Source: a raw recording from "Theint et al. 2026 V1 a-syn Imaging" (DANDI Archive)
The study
Thy1-jRGECO1a mice were injected in primary visual cortex (V1) with alpha-synuclein pre-formed fibrils, which seed aggregates like those of Lewy body dementias, or with a control solution. They were imaged awake through a cranial window over the following months, to ask how this pathology affects spontaneous and visually evoked activity.

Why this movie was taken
It is one of many sessions, not chosen for its content, and may be uneventful. It shows upper-layer V1 4 months after injection; the file does not give the treatment. Left: two-photon jRGECO1a fluorescence, brighter when neurons and their processes fire; aggregates are not reported. Right: dF/F of the same field against each pixel's 30th percentile, black 0% to white +71%; faint flickering grain is photon noise. By protocol, gratings in one of 8 directions were shown to the opposite eye for 1 s, with 3 s of gray between; onsets and directions are not in the file. The clip runs 0 to 59.6 s, 150 frames about 0.4 s apart, each averaging 4 raw frames (10 Hz), so fast events are blurred. Frames were rigidly aligned, but motion in depth remains; bleaching is uncorrected. Pixels are 1.1 µm; the view may be rotated or mirrored.

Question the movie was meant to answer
Which cells or processes in this field, if any, change in fluorescence during grating viewing, when, and how strongly?

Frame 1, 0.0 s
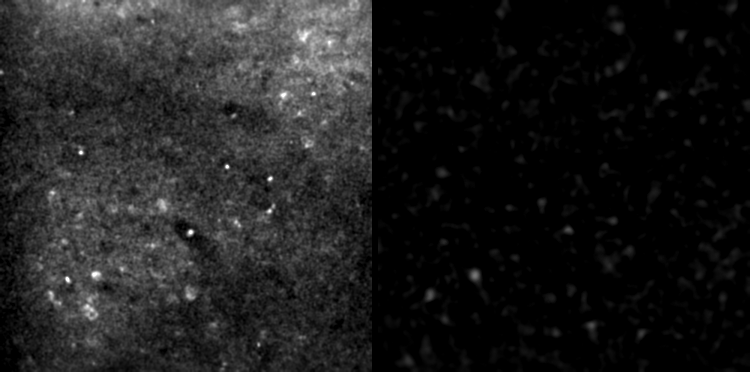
The field is a patch of upper-layer V1 in which Thy1-driven jRGECO1a labels mainly excitatory pyramidal neurons, whose dendrites and axons, packed together, give the diffuse neuropil glow. Spikes open voltage-gated calcium channels, and calcium binding brightens the indicator within tens of milliseconds; the signal then fades over several hundred. Retinal input reaches these cells through thalamus and layer 4, and in healthy mouse V1 many respond selectively to particular grating directions, while recurrent excitation and local inhibition set how many join in. The experiment asks whether alpha-synuclein seeding alters that balance, although this animal could be a control.

The network is now mostly quiet: dF/F is near zero across the neuropil, with no shared rise to suggest a population response. A few compact spots sit modestly above baseline. The strongest coincides with a bright soma-like body in the cell-rich area and has a faint tail that may be a proximal dendrite, so it is probably a neuron with residual or ongoing calcium entry. Another falls on a bright punctum inside a dark gap, probably a vessel, where slight motion could mimic activity. The small, intense puncta may be indicator accumulated in lysosomes or lipofuscin, and their resting brightness does not indicate firing.

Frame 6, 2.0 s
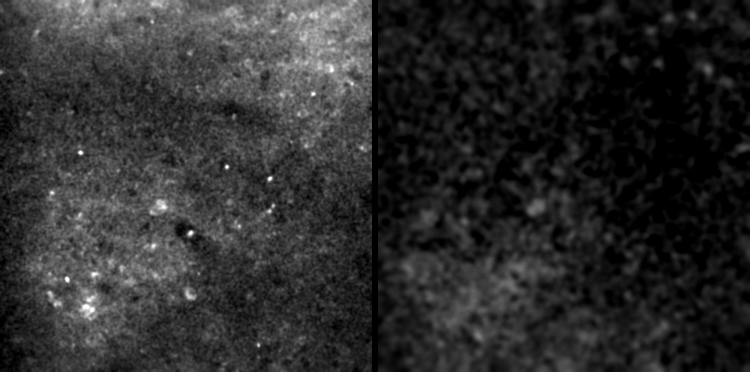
The network has moved from a few neurons firing singly to the first sign of shared activity. A soma in the cell-rich area, only faintly raised at the start, brightens sharply at 0.4 s and has faded by about 1.2 s, as expected for a short spike burst followed by calcium clearance. The neuron noted earlier stays up at 0.4 s and is back near baseline by 0.8 s, which supports a decaying transient. Another soma, just beside the dark probable vessel, switches on at 1.2 s and stays raised through 2.0 s, probably through continued firing.

At 2.0 s the neuropil around the cell-rich cluster rises diffusely, by roughly 10–20%, while the opposite side stays within a few percent of baseline. This could be calcium entry in many dendrites and axons as local input arrives. Fixed puncta and dark gaps keep their place and sharpness, so a shift in depth is a poor explanation. A grating or spontaneous activity could each cause it; one frame cannot separate them.

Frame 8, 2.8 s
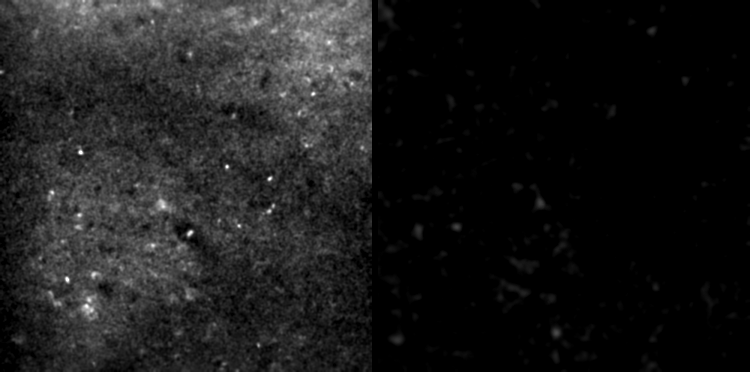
The shared neuropil signal lasts about 0.8 s and then ends abruptly. At 2.4 s it is as strong around the cell-rich cluster as at 2.0 s, roughly 10–15% above baseline, but patchier; by 2.8 s it is gone and nearly the whole field sits several percent below baseline. In other Thy1-jRGECO1a mice the indicator's half-decay is about 0.11–0.18 s (PMC6181368), so ordinary calcium clearance can account for so quick a local fall. Quiet regions darken too, so activity may also have dropped across the whole network, although a change in blood volume or a small depth shift could add to that. Puncta, dark gaps and the vessel stay where they were and keep their sharpness, so a large shift is unlikely. The earlier rise is therefore best read as real, local activity.

The soma beside the vessel is still raised at 2.4 s; its small remnant at 2.8 s is probably decaying calcium. Two compact spots in the cell-rich half, bright at 2.4 s, outlast the drop weakly. They may be active cells or processes whose signal is fading.

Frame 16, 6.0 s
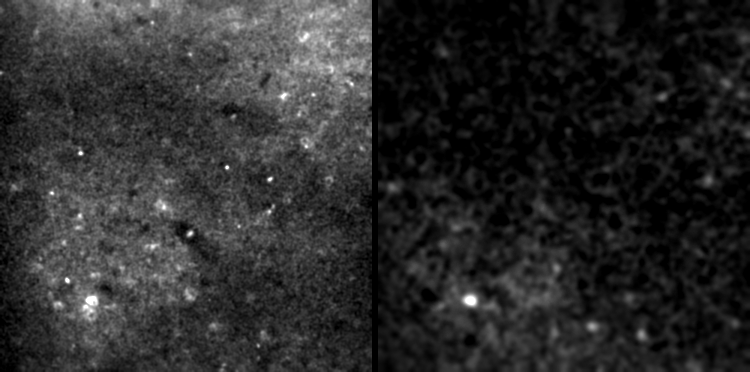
One neuron in the cell-rich cluster fires strongly at the end of this interval: its soma is near baseline at 5.6 s and reaches the +71% display limit at 6.0 s, with no matching jump in its immediate neighbours. Such a fast, isolated rise is best explained by a spike burst. The neuropil around the cluster rises with it by roughly 10%, while most of the opposite side stays low. This repeats the patchy rise at 2.0 s, one 4 s grating cycle earlier, so local visual input is a plausible cause, though two events cannot establish a rhythm.

Before this, the field-wide darkening deepens to about 13% below baseline at 3.6 s and lifts by 4.4 s. Puncta and dark gaps keep their positions and relative contrast throughout, so the imaging plane has probably not moved far; a network-wide drop in resting neuropil activity or a change in blood volume could each produce it. A soma near the field's edge is raised from 4.4 to 6.0 s, probably through sustained firing. Another, across the field, peaks at 5.2–5.6 s and largely fades by 6.0 s, like a brief transient.

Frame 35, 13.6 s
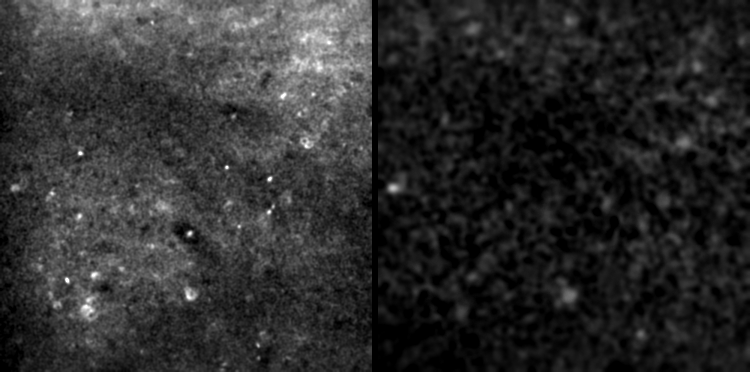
The same cell-rich cluster stays active, and one of its neurons fires again in step with the local neuropil. The neuron that fired at 6.0 s is still at the +71% display limit at 7.2 s, long enough to suggest continued spiking, and is near baseline by 8.4 s. At 9.6 s a distinct soma about one cell body away brightens. At 10.0 s the first neuron fires strongly once more, reaching the display limit at 10.4 s and still raised at 11.2 s, and a soma at the cluster's outer edge flashes with it at 10.4 s.

The neuropil around the cluster rises with this second burst, from about 3% at 9.6 s to 8–9% at 10.0–10.4 s, twice what the far side shows. It comes 4 s after the rise at 6.0 s and 8 s after the one at 2.0 s, so three rises now fit the 4 s grating cycle and visual drive becomes more plausible. Several somata near the top edge light up in the same two steps. A fainter rise near 8.4 s spans the whole field and could be diffuse input.

At 13.6 s an edge soma is clearly raised, and the ring-shaped soma below the vessel more modestly; either could be firing outside the shared events.

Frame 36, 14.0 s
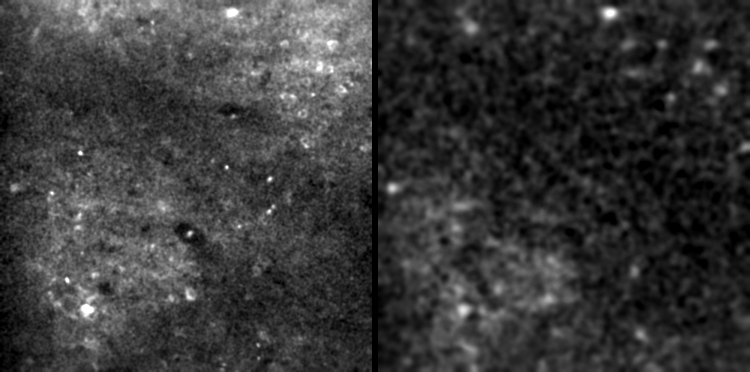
The local network around the cell-rich cluster becomes active together again: within one 0.4 s step its neuropil rises diffusely, by roughly 15–25%, from the cluster toward the vessel, while the center and far side rise much less. Calcium entering many dendrites and axons during shared input would produce this. A soma in the cluster, close beside the one that fired at 6.0 and 10.0 s, joins in more strongly, its outline now filled and bright, consistent with spiking.

This rise comes 4 s after the one at 10.0 s, and like those at 2.0 and 6.0 s it falls on the same beat of the grating cycle. That makes visual drive the leading explanation, though without known onsets it remains unproven.

Somata elsewhere join on the same step. One at the top edge jumps from about 10% to near the display limit, and several ring-shaped somata on the far side brighten. Puncta, dark gaps and the vessel keep their positions and sharpness, so these cells are probably firing rather than newly in focus. The soma below the vessel sinks into the brightening neuropil around it, like a decaying transient, and the other edge soma stays raised.

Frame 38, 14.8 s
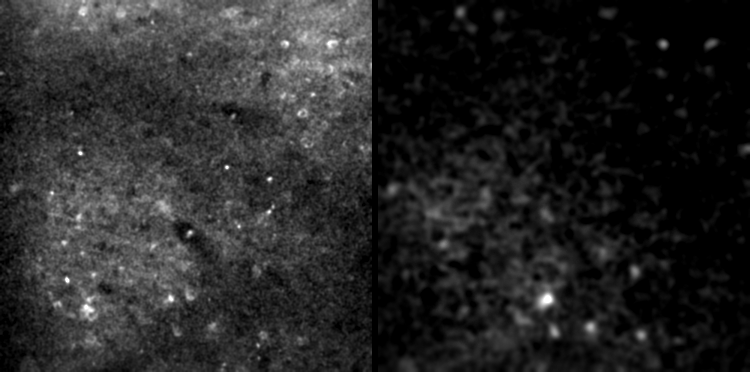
The shared activity is breaking up into a few individually active cells. The neuropil around the cluster stays raised at 14.4 s and extends beyond the vessel, then halves to about 8% by 14.8 s as the opposite side falls to or just below baseline. With a half-decay near 0.15 s in other Thy1-jRGECO1a mice (PMC6181368), clearance of calcium once input stops is enough for this. The cluster side remains relatively higher, so some local activity probably persists.

The clearest responder is a compact body between the cluster and the ring-shaped soma below the vessel. It brightens with the neuropil, nears the display limit at 14.4 s and remains there at 14.8 s, against the falling background. The structures around it hold their place, so sustained spiking is a good explanation.

The bright cluster soma is still raised at 14.4 s and near baseline by 14.8 s. Two top-edge somata are bright together at 14.4 s, then drop sharply, as brief bursts would. Several fainter somata beyond the cluster also rise at 14.4 s, perhaps drawn in by the same input.

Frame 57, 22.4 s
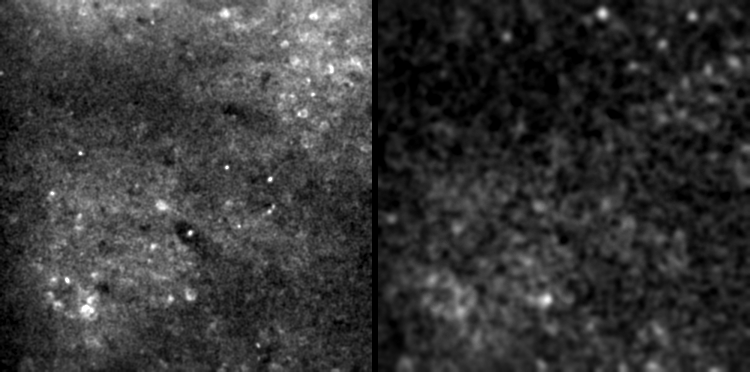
The network around the cell-rich cluster settles, then becomes active together twice more. Its neuropil is near baseline at 16.0 and 17.2 s, rises from 18.0 s to about 14% at 18.4 s, has largely faded by 20.0 s and rises again to about 16% at 22.4 s. With the earlier rises near 2, 6, 10 and 14 s, every grating cycle so far has one, and the far side rises less. Grating-driven input is now a strong explanation, still unproven without onsets.

Some cells recur and others change. The cluster soma brightest at 18.0–18.4 s is the one that fired at 6.0 and 10.0 s, so one neuron has joined at least three rises strongly. The compact body between the cluster and the ring-shaped soma, silent at 16.0 s, returns weakly by 18.4–20.0 s and strongly at 22.0–22.4 s. Differing direction preferences could explain why a cell joins some rises and not others.

Ring-shaped somata on the far side brighten modestly at 22.4 s. Puncta and dark gaps there are unchanged, so weak firing is more likely than refocusing. The field-wide dip at 21.2 s is only a few percent.

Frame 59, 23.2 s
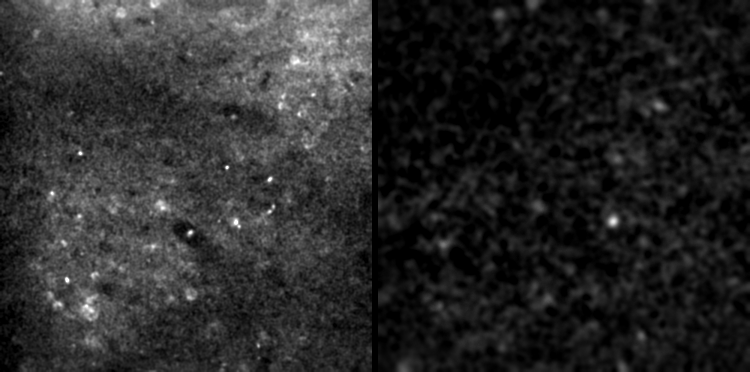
The shared activity around the cell-rich cluster ends quickly: its neuropil falls from about 16% to 11% at 22.8 s and 4% at 23.2 s, level with the far side. The far side changes little, and puncta and dark gaps stay in place, so clearance of calcium after a brief input explains this well.

The compact body outlasts the neuropil, peaking at 22.8 s much as it did at 14.8 s, which suggests continued spiking. It then loses most of its signal within 0.4 s. In other Thy1-jRGECO1a mice the signal halves in about 0.11–0.18 s (PMC6181368), so so sharp a fall is what the end of a burst should look like. Its repeated return on the same beat as the neuropil therefore supports real firing.

Across the vessel, a small body beside bright puncta switches on as the cluster goes quiet, from about 20% at 22.8 s to 50% at 23.2 s. It is probably a spiking cell or process whose activity follows the shared rise rather than joining it.

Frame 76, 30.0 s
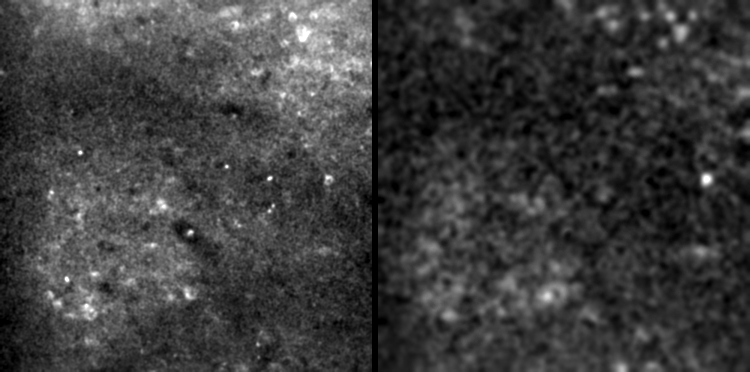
The network around the cell-rich cluster stays quiet for most of this interval, then becomes active together again. Its neuropil rises from near or below baseline at 28.8 s to about 18% at 30.0 s, probably as shared input drives calcium into many dendrites and axons. The timing fits the 4 s grating cycle, but nothing comparable appears at 26.0–26.4 s, the first cycle without a rise, so a visual response may be unreliable or depend on direction.

Beside the ring-shaped soma, a small body, probably the compact one noted earlier, jumps with the neuropil, adding to the case for its firing.

Before this, two neighbouring somata at the cluster's outer edge are raised at 24.4 s. One persists, weakening through 26.4 s, is gone at 27.6 s and returns by 28.4–28.8 s, consistent with repeated firing that ignores the grating rhythm.

At 30.0 s a far-side soma nears the display limit and several top-edge somata rise together, as at 14 s. Puncta and dark gaps near them are unchanged, so shared input to these cells is a better explanation than a depth shift. The far-side neuropil rises too, by about 12%, so this event is broader than the earlier ones.

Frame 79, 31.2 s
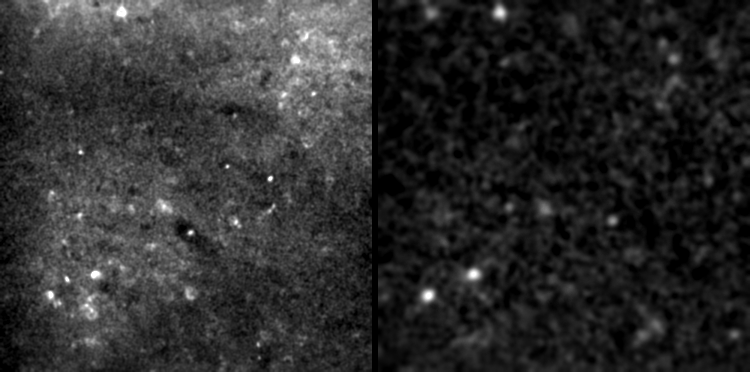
Two neurons in the cell-rich cluster now fire nearly together, after the broad neuropil rise has begun to fade. Both somata brighten modestly at 30.4 s, reach the display limit at 30.8 s and are only slightly dimmer at 31.2 s. That stepwise climb suggests calcium building up over a spike train. A bright punctum close by stays steady and both somata remain bright as the wider field changes, so firing explains them better than refocusing. Shared input or similar direction preference could link them, but one joint event cannot show this.

The neuropil falls by half at 30.4 s, recovers to about 14% at 30.8 s and is near 7% at 31.2 s. A soma beside the vessel brightens with that recovery, then fades, like a brief transient.

The far-side soma stays high through 30.4 s, weakens at 30.8 s and is nearly gone at 31.2 s. Several top-edge somata fade over the same steps, each much as a burst ending should, while another at the top edge and a small body across the vessel brighten. That body also lit up about 1 s after the 22.4 s rise, so it may favour the time just after shared activity.

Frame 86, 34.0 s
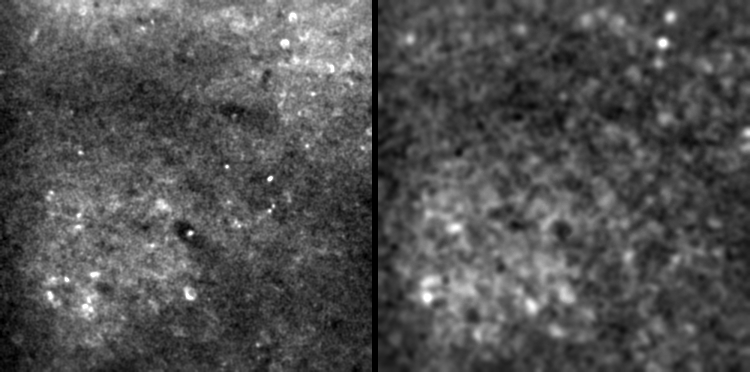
The network around the cell-rich cluster gives its strongest shared response so far: its neuropil, raised by about 11% at 33.6 s, climbs to roughly 30% at 34.0 s, probably as shared input drives calcium into many dendrites and axons. This comes 4 s after the rise at 30.0 s, again fitting the grating cycle. The far side rises too, from about 13% to 20%, so part of the signal is field-wide, as arousal or a wider drive would make it. Top-edge somata brighten with it, as they did at 14 and 30 s, while puncta and dark gaps stay sharp, so they are probably firing.

Before this, the two cluster somata stay bright, dip together at 32.0 s and recover by 32.8 s. Repeated spiking could sustain them; the ring-shaped soma brightens briefly as they dip. One then fades at 33.6 s while the other stays high, so their signals are not locked together.

The body across the vessel peaks at 32.0 s and declines over the next 2 s, a slow fade that suggests tapering spiking. A soma near the field's center-top is raised from 32.8 to 33.6 s, then merges into the rising background.

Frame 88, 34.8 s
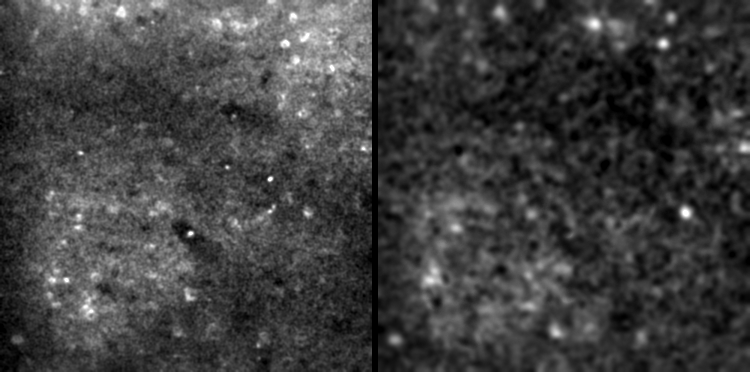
The shared activity around the cell-rich cluster fades over about 0.8 s, from roughly 31% to 20%, slower than the indicator alone would decay, so input to these dendrites and axons probably tapers rather than stopping at once. The ring-shaped soma keeps its ring and the puncta and dark gaps stay in place, so the imaging plane is fairly steady. That strengthens the case that the 34.0 s rise was real activity.

Two neighbouring somata at the cluster's outer edge outlast the first part of the fall: one climbs to the display limit at 34.4 s as the other stays bright, consistent with continued spiking. The compact body fades more gradually, like a decaying transient.

By 34.8 s one of the outer-edge somata has dropped by more than half while its neighbour is still high. Somata near the top edge come up, and a body across the vessel jumps to the display limit in this same step. With the fixed structures around them little changed, these are probably short bursts, although a single frame cannot show how long they last.

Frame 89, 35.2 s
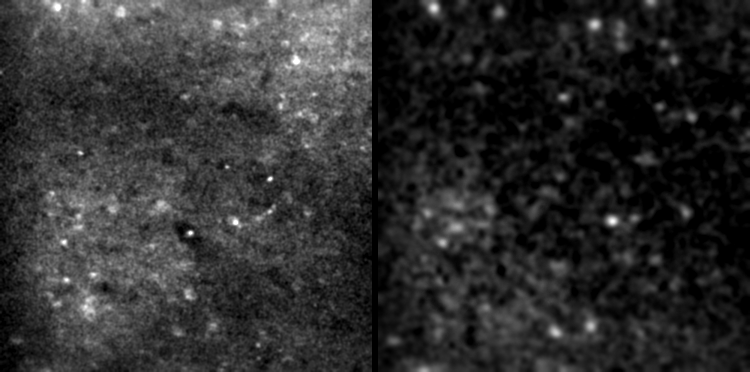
The network's shared activity has now largely ended, with a remnant left in the cell-rich cluster. Neuropil there stays roughly 10–20% above baseline while most of the far side falls to within a few percent of it, as calcium clears from dendrites and axons. Puncta and dark gaps keep their positions but lose a little contrast in this frame, so a small depth shift may add to the changes in faint somata.

The body across the vessel that reached the display limit at 34.8 s falls by more than half in one step. In other Thy1-jRGECO1a mice the signal halves in about 0.11–0.18 s (PMC6181368), so a brief burst that has ended explains it well. Another body, closer to the vessel, lights up as the neuropil falls. It is the one that did so after the rises at 22.4 and 30.0 s, so it may respond as the shared activity, and perhaps the grating, ends. The two outer-edge cluster somata sink back into the neuropil.

One small soma beyond the cluster stays bright, making sustained calcium entry plausible there.

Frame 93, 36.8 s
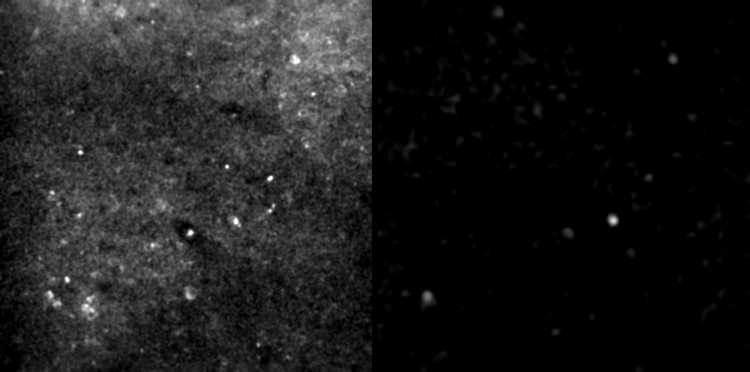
The ring-shaped soma below the vessel fires a strong, brief burst, the clearest single-cell event so far. It is near baseline at 35.6 s, reaches the display limit at 36.0 s with its ring filled in, is dimmer at 36.4 s and back near baseline at 36.8 s. Its ring is still in view after the signal has gone, so calcium entry and clearance explain this better than refocusing.

A soma at the cluster's outer edge follows about 0.4 s later: moderate at 36.0 s, bright at 36.4 s, weaker at 36.8 s. The neuropil makes no comparable rise, so a few cells are firing rather than the local population. If the 30 and 34 s rises mark gratings, this burst falls about 2 s later, probably during gray, and could be spontaneous.

At 36.8 s nearly the whole field drops several percent below baseline, including quiet regions, while puncta and dark gaps hold position. Lower background activity, a change in blood volume or a small depth shift could each cause this. The body nearest the vessel stays raised throughout, so it is probably firing for more than a second after the shared rise has ended.

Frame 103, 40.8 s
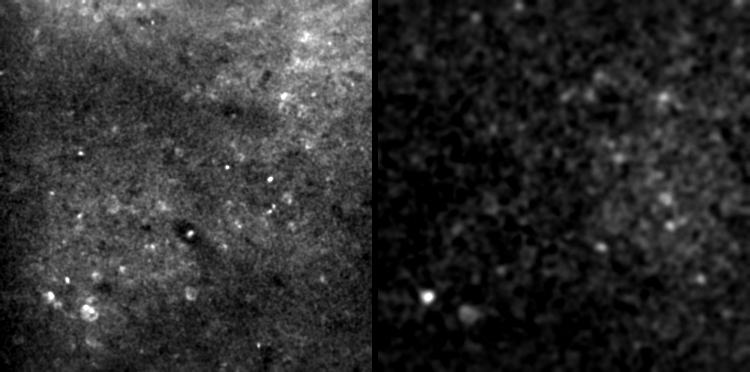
The cell-rich cluster responds mainly through single neurons taking turns. One cluster soma climbs from moderately raised at 37.6 s to the display limit at 38.0 s, is still there at 38.8 s and has largely faded by 39.6 s. It is the same neuron that fired at 6.0, 10.0 and 18.0 s, always on the same beat of the 4 s cycle, and neuropil nearby rises weakly with it, by about 5%. Its onset comes 4 s after the 34.0 s rise and its duration suits a 1 s grating, so it is the best single-cell candidate for a visual response. A soma at the cluster's outer edge then switches on at 40.0 s and stays bright at 40.8 s, probably during gray if that timing holds.

Across the vessel, the body nearest it lights up again at 39.2 s, once more just after the shared beat. A second body farther out peaks around 39.2–40.0 s and is dimmer at 40.8 s, as neuropil on that side rises by about 10%, the reverse of the usual cluster-side pattern. Fixed puncta and dark gaps there are unchanged, so this is probably local activity outside the usual rhythm.

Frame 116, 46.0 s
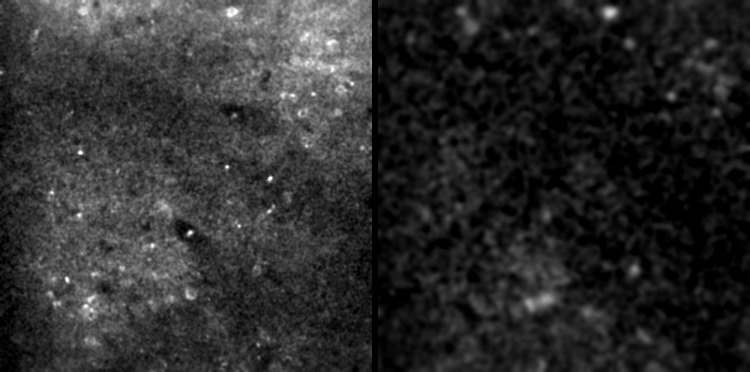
The cluster's activity passes between neighbouring neurons, then becomes local and shared. The outer-edge soma that switched on at 40.0 s stays bright through 41.6 s and fades at 42.0 s, as the neuron that fired at 38.0 s rises again and nears the display limit at 42.4 s. The ring-shaped soma fills in then, with only a weak neuropil rise beside it. By 43.2 s the ring-shaped soma's signal has gone while its ring remains, so it probably fired.

The tissue stays mostly quiet at 44.4–45.2 s, after a brief return near 44 s of the body nearest the vessel. At 46.0 s neuropil between the cluster and the ring-shaped soma rises modestly, by about 8–16%, and a compact body there, probably the one noted earlier, brightens more strongly with a close neighbour. Both 42.0–42.4 and 46.0 s fall on the 4 s beat, strengthening the case for visual drive. Top-edge somata light up at both times, as at 10, 14, 30 and 34 s. Puncta and dark gaps do not shift with them, so these cells probably share the input rather than moving into focus.

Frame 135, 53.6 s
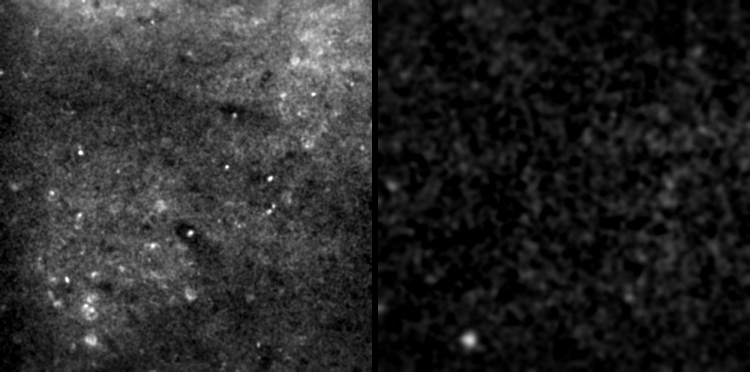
The cell-rich cluster mostly fires through single neurons here, with one weak shared response near 50 s. The neuropil rise and paired bodies seen at 46.0 s are gone by 47.2 s. At 50.0 s neuropil around the cluster rises again, by about 7% against 2% on the far side, and the neuron that fired at 38.0 and 42.4 s joins it modestly while a top-edge soma flashes to the display limit. This falls on the 4 s beat and gives further support to visual drive.

A soma at the cluster's outer edge is raised at 48.4 s, slightly stronger at 49.6 s, near baseline at 51.2 s and weakly back at 52.4 s, which could reflect intermittent spiking.

At 51.2 s a far-side soma nears the display limit while several smaller bodies light up around it, and most are gone by 52.4 s. The structures beside them hold position, so brief firing is more likely than refocusing.

The clearest single-cell event at the end is a soma just beyond the cluster, raised from about 52.8 s and strongly by 53.6 s. It was already visible when dim, and neighbouring puncta hold position, so a spike burst is likely.

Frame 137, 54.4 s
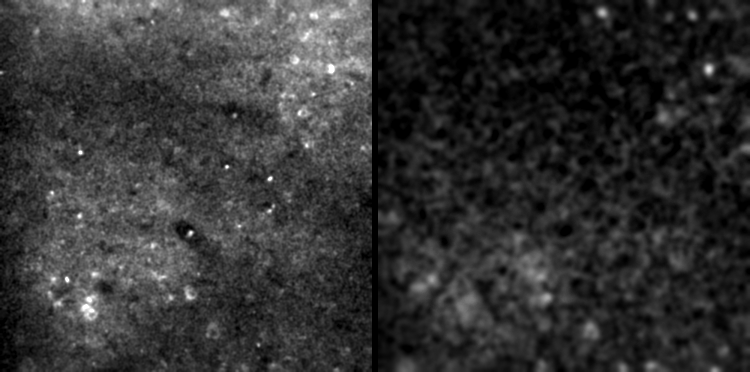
The network around the cell-rich cluster becomes active together again: its neuropil rises to about 6% at 54.0 s and 13% at 54.4 s, with patches above 20% between the cluster and the ring-shaped soma. Shared input driving calcium into many dendrites and axons would produce this local, stepwise build-up, and a small body beside the ring-shaped soma, probably the compact one, brightens with it. The neuron that fired at 38.0 and 42.4 s climbs alongside. The onset falls 4 s after the 50.0 s rise, so it fits the grating cycle once more.

Several top-edge and far-side somata brighten at 54.0 s, before the neuropil peaks, and one on the far side rises strongly over both steps. Puncta and dark gaps stay sharp and in place, so these cells are probably firing to the same drive rather than coming into focus.

The soma bright at 53.6 s loses most of its signal within 0.4 s. In other Thy1-jRGECO1a mice the signal halves in about 0.11–0.18 s (PMC6181368), so that is compatible with a spike burst that has just ended.

